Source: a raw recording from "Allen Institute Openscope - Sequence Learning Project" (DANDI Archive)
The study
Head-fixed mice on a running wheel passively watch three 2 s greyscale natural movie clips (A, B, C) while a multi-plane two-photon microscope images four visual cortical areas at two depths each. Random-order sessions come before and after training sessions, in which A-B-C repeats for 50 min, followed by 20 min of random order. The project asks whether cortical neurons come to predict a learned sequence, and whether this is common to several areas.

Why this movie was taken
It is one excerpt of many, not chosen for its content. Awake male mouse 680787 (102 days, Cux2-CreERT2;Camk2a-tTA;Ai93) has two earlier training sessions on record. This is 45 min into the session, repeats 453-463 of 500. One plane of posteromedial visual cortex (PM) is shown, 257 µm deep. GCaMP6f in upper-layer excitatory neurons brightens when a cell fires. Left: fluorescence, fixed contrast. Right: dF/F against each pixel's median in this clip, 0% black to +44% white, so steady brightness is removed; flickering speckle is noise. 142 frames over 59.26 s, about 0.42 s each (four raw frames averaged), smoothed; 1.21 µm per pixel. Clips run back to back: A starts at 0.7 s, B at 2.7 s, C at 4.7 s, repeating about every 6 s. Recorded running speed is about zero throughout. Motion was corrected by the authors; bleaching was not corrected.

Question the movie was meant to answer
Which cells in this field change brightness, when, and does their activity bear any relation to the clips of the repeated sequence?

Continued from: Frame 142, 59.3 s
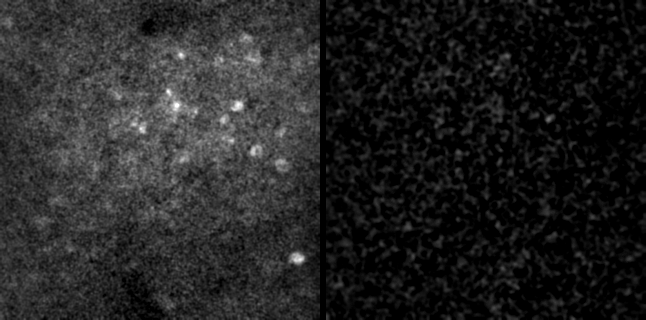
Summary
Upper-layer excitatory neurons in PM fire sparsely because local inhibition checks their visual and cortical drive. Spikes admit calcium, which GCaMP6f reports as a fast rise and slower decay. Activity passed among small, changing groups throughout the minute: a few cells late in C at 0.0 s, a busy stretch across C and A at 23–27 s, two cells late in C at 30.3 s, and a near-silent field late in A at 32.4 s. A right-edge neuron stayed saturated across C and A (23.5–25.6 s) and fired again late in B (34.5 s) and in A (37.4 s). Four neurons were bright together at the end of B at 46.7 s. The lower-right neuron burst in B at 10.1, 15.6 and 51.3–51.7 s, its processes lighting in the last two; its final load cleared over about five seconds. By 59.3 s the field was quiet again. Background haze came and went evenly across the field, with at most a weak link to the sequence and no detectable change of focus.

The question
Partly. The movie shows which cells brightened and when, and a weak relation to the sequence across the field, but no cell that responds on every repeat. After local background was removed, 10 of 73 active cells varied with sequence phase at p<0.05, against 0–7 at ten wrong repeat periods. With only the field's median removed, 24 of 100 did, against 0–8; a random-order excerpt from the same mouse showed no such excess. The clearest single cells are a far-left neuron, up early in C in five of ten Cs (17.2, 23.5, 35.3, 41.2, 53.4 s) but also in B, and a small cell near the top, up in A (19.3, 31.9, 50.0 s). Picked from 73, neither is secure. The lower-right neuron's three bursts fell 0.5–1.4 s into B, but it missed most of ten Bs and rose in early C at 41.2 s; in that random-order excerpt, the neuron at the matching position fired in C as well as B. Many others fired in more than one clip, including the right-edge neuron (24.4, 34.5, 37.4 s) and the corner neuron (42.4, 45.4, 50.0 s). The late-B rises at 34.5, 46.7 and 52.5 s involved mostly different cells, so anticipation of C is unproven. A relation to phase could come from the images alone; learning cannot be judged without comparison sessions.

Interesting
1. The lower-right neuron's dendrites lit with its soma at 15.6 and 51.7 s and were gone within about a second, while the soma stayed saturated. Back-propagating spikes open calcium channels in such dendrites in layer 2/3 cells [PMC8979587], so faster dendritic clearance is plausible. I am fairly sure of the tree, less of the mechanism, since a weak signal also reaches the noise sooner. Faster, unsaturated volumetric imaging would test it.

2. The same neuron fired in two successive Bs, perhaps a third, then gave no clear B burst for four repeats before the one at 51.3 s. Sparse episodes of varying gain are known for movie responses in primary visual cortex [PMC8397750]. Slow changes in arousal could gate it although the mouse sat still. This is a guess; relating bursts to pupil size over all 500 repeats, against shuffled timing, would test it.

3. A left-hand neuron rose in mid A on four successive repeats (31.9, 37.8, 44.1, 49.2 s), weakly at first, then saturating and continuing into B. It could be a clip response whose gain grew, or chance followed by one large spontaneous burst. Confidence is low. Its average over all repeats, and in random order, would separate the two.

